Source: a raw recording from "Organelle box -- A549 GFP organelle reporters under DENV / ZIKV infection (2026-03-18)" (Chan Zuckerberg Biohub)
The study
Live A549 human lung adenocarcinoma cells, each well carrying one GFP-tagged organelle marker, were imaged in 3D every 6 hours on a spinning-disk confocal under four conditions: two uninfected replicate wells, Dengue virus and Zika virus. With this marker there are 16 uninfected fields (wells A2, B2), 8 Dengue (C2) and 9 Zika (D2).

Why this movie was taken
It is one uninfected control field, well A2, from that collection, for comparison with the infected wells; nobody chose it for what it shows. Left: GFP-tagged TOMM70, a marker for the mitochondrial outer membrane, as a maximum projection that may not span the cells' whole depth, reduced in size, gamma 0.7, fixed contrast; the brightest parts can saturate. Right: label-free phase of the same field, one plane. 0.353 µm per pixel. Only 4 frames, at 0, 6, 12 and 18 h after the first; cells can move, divide or detach unseen between them. No virus was added to this well. No added correction for bleaching, drift or focus. Fields of one well may overlap and are not independent replicates.

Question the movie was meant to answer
In uninfected cells, what do the mitochondrial marker and the cells look like over 18 h, and what, if anything, changes between frames?

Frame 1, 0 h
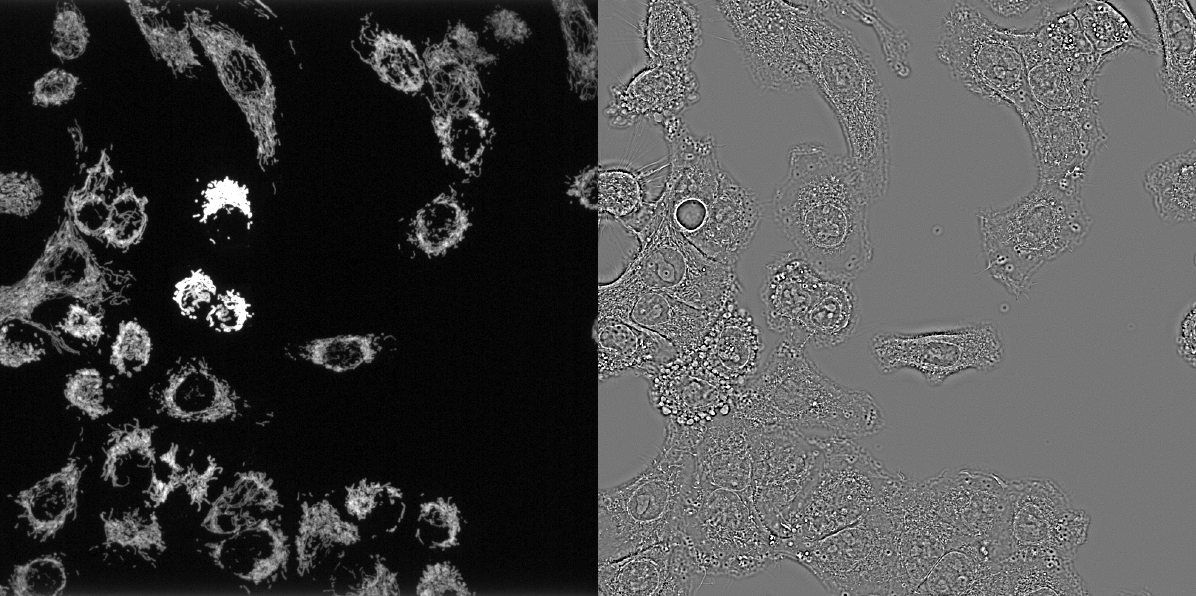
These are A549 lung adenocarcinoma cells growing as flat epithelial islands, covering just under 60% of the field. TOMM70-GFP marks the mitochondrial outer membrane, where TOMM70 receives chaperone-bound precursor proteins for import; it also relays MAVS antiviral signalling (PMC7583919). Mitochondria constantly fuse, divide and travel along microtubules, so their shape reflects that balance and the cell's shape. This uninfected well gives a baseline for Dengue and Zika.

Most cells are spread and in interphase, with short to medium tubules around a mitochondria-poor nucleus; elongated cells stretch longer filaments along their axis. Not all are flat: one at the left edge has rounded, tethered by retraction fibres, probably around mitosis though no chromosome plate shows, and two compact cells above it have ruffled or blebbing margins.

Variation is already large. Three cells carry far more TOMM70-GFP, saturating the display, their mitochondria short, thick and crowded near the nucleus; two lie side by side and may be sisters. High expression may itself promote clustering, but saturation also exaggerates thickness. On the left, mitochondria ring two neighbouring spaces: a nucleus, and a smooth, sharply edged round body about 9 µm across, probably a vacuole or engulfed material. Cells just below are packed with vesicles, perhaps stressed. Rounding, crowding or vacuolation alone therefore cannot indicate infection.

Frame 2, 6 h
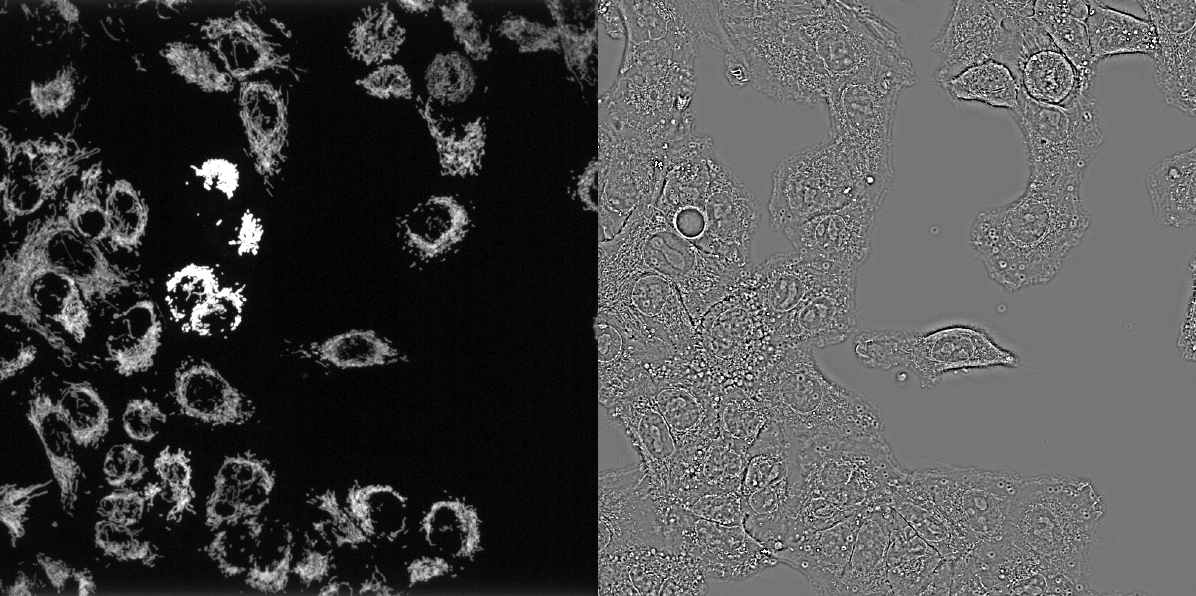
The epithelium is proliferating and spreading, now over about 64% of the field. The single strongly expressing cell above the bright pair has been replaced by two bright cells, each with a nucleus in phase, so it most likely divided unseen and shared its mitochondria between daughters. The lower bright pair has spread, its mitochondria now ringing larger nuclear regions, which fits sisters re-flattening after an earlier division. Their mitochondria stay short and thick, so high TOMM70-GFP has not stopped growth or, apparently, division.

The upper right island probably gained a cell too: where one cell lay there are now two, one of them compact, and their combined TOMM70 signal is close to that of the single cell. Beside them a cell has rounded up on retraction fibres. Its mitochondria fill the small footprint except for a narrow slit where phase shows a dense bar, possibly a chromosome plate seen edge-on, so mitosis is likely.

On the left, spread cells lie where the rounded and ruffled cells were, so those probably re-spread or divided. The vesicle-packed cells look flatter, with fewer large vesicles, so that state may be reversible. The round body persists, still about 9 µm across and ringed by mitochondria. Most other cells keep tubular networks; I see no culture-wide fragmentation.

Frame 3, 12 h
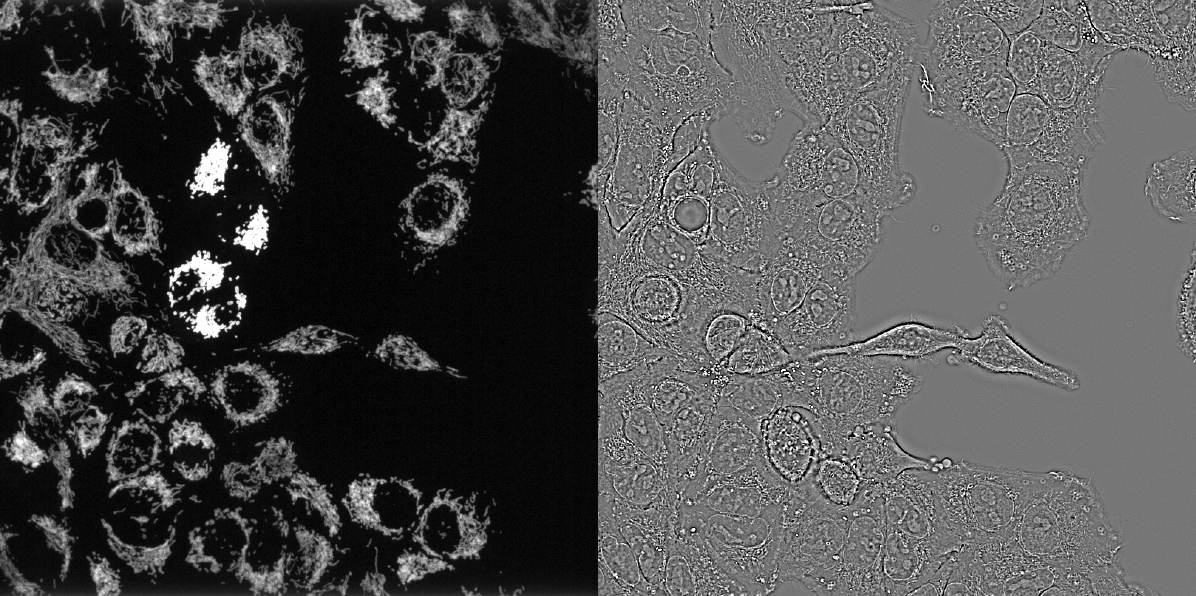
The epithelium keeps proliferating and now covers about 72% of the field. Where the rounded cell lay in the upper right island there are two neighbours with a sharp border between them, both with dim, filamentous TOMM70, which supports the earlier mitosis reading. The lone cell in the gap has become two tapered cells joined end to end, each with mitochondria along its axis. It may have divided unseen, but each cell carries about as much TOMM70 signal as the single one did, so a cell arriving from the sheet is also possible. Inside the sheet, two compact, phase-bright-edged cells replace a vesicle-rich cell with a mitochondrial crescent; together they hold about its TOMM70 signal, so they are probably new sisters.

Another cell in the left part of the sheet has rounded, with curled mitochondria over its coarse interior. Further down, two rounded, granular cells have appeared, one holding its mitochondria as two caps around a clear centre. I see no chromosome plate in these three, so mitosis and stress both remain possible.

All four strong expressors persist, their mitochondria still short and crowded; the lower pair's clusters have moved apart. The round body has enlarged to about 10–11 µm and its bright rim has faded, as if it swelled or flattened. Mitochondria elsewhere stay mostly tubular, with no culture-wide fragmentation.

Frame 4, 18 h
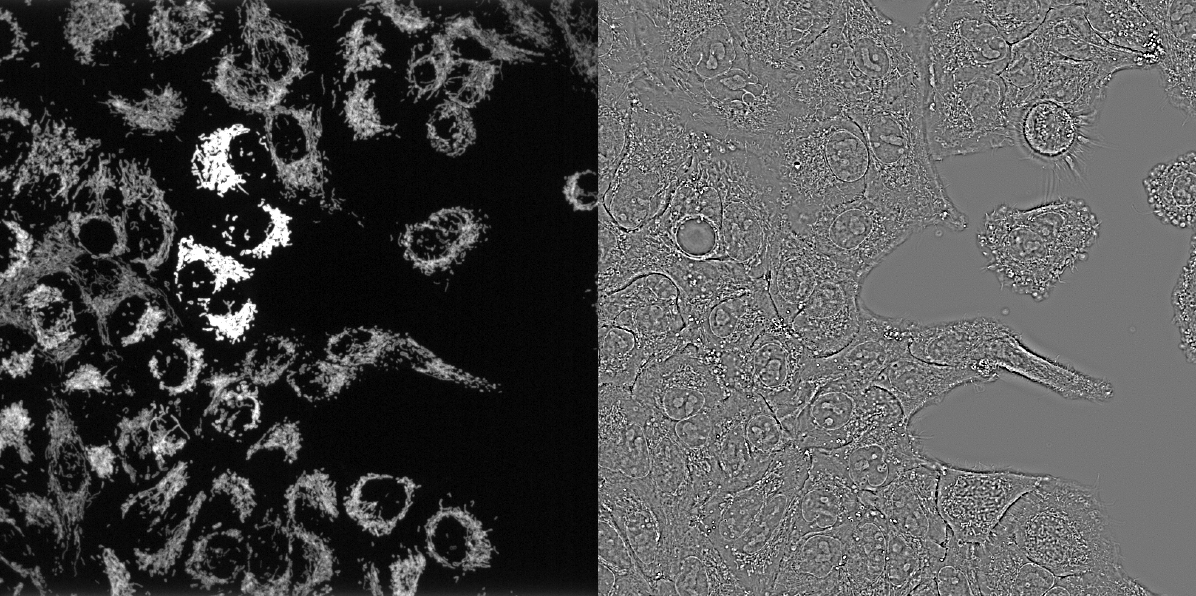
The sheet keeps closing its gaps, reaching about 77% of the field, and mitochondria rearrange as cells change shape. The tapered pair has merged with the spreading edge; its outer cell extends a long process filled with aligned mitochondria, probably migration with mitochondria following microtubules.

All four strong expressors now hold mitochondria as crescents around wider nuclear regions, with more separate short tubules. This fits flattening after division in the upper pair and suggests that their earlier crowding partly reflected cell shape, not only TOMM70-GFP level. The compact pair inside the sheet also seems to have flattened, supporting the sister reading. The rounded cell on the left has given way to two mitochondrial masses with what look like two nuclear outlines, a possible division.

The two rounded, granular cells are gone; flat cells with clear nuclei lie there, so they probably re-spread, though detachment is possible. A cell at the upper right island's edge has rounded on retraction fibres, probably entering mitosis, though I see no chromosome plate. Its lower neighbour has separated, with a ruffled or blebbing margin, and shows two overlapping nuclear outlines within one border where one large nucleus lay, so it may be binucleate or newly dividing.

The round body has grown to about 12 µm, still ringed by mitochondria. Uninfected mitochondria still vary widely, without culture-wide fragmentation.

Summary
A549 cells grew as an epithelium while their mitochondria, outlined by TOMM70-GFP, kept rearranging. Mitochondrial form depends on fusion, fission and microtubule transport, and here it largely followed cell shape: rings or crescents around nuclei in compact cells, aligned filaments in elongated ones.

At 0 h, islands were separated by open substrate, three cells expressed the marker very strongly, some cells were packed with vesicles, and a few at the left edge were rounded or ruffled. By 6 h those had given way to spread cells, one strong expressor and one upper right island cell had each apparently become two, and another island cell had rounded, with a possible chromosome plate. By 12 h two cells occupied its place, the lone cell had become a tapered pair, a vesicle-rich cell had become two compact ones, and three more cells had rounded. By 18 h the tapered pair had merged with the sheet, flat cells occupied the granular cells' place, one cell had rounded with retraction fibres, and its separated neighbour showed two nuclear outlines. Divisions are inferred from before-and-after frames; no chromosome separation was seen.

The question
Partly answered. All four frames show mostly tubular mitochondria around clear nuclei, large cell-to-cell variation in brightness and shape, and no culture-wide fragmentation or collapse. Typical TOMM70 brightness outside the brightest cells stayed level. Cells covered about 58, 64, 72 and 77% of the field at 0, 6, 12 and 18 h. Individual cells changed by probable division (0 to 6 h, 6 to 12 h, possibly 12 to 18 h), rounding (seen in every frame), elongation (6 to 18 h) and local loss of vesicles (0 to 12 h). Vacuolation, rounding and crowded mitochondria therefore occur without added virus; two other uninfected fields also contain rounded and vesicle-packed cells. Six-hour gaps hide fusion, fission and cell fates; saturation obscures the brightest cells. One field cannot set the normal range or show how infected cells differ.

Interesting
1. A round body stays ringed by mitochondria in every frame and enlarges from about 9 to 12 µm after 6 h, while its phase-bright rim fades. It is smooth, with no nucleus visible inside, which favours a swelling vacuole, but a degraded engulfed cell or flattening as its host spreads is possible. Growth in outline is clear, identity uncertain. Membrane, LAMP1 and DNA dyes in 3D would distinguish these.

2. Strong TOMM70-GFP persists through a probable division, with short, crowded mitochondria that separate somewhat as cells flatten. Expression may be heritable, and excess TOMM70 may promote clustering. I am fairly confident of persistence, not of cause. Sorting cells by expression and imaging unsaturated alongside an independent mitochondrial dye would test this.

3. At 12 and 18 h, the mitochondrial crescents or caps of each bright pair lie on roughly opposite sides of their nuclei. Sisters may inherit mirrored organization, perhaps through centrosome position, but neighbour contact could do the same. Confidence is low: two pairs, one with unseen origin. Imaging every few minutes with centrosome and microtubule markers, comparing sisters with unrelated neighbours, would test it.

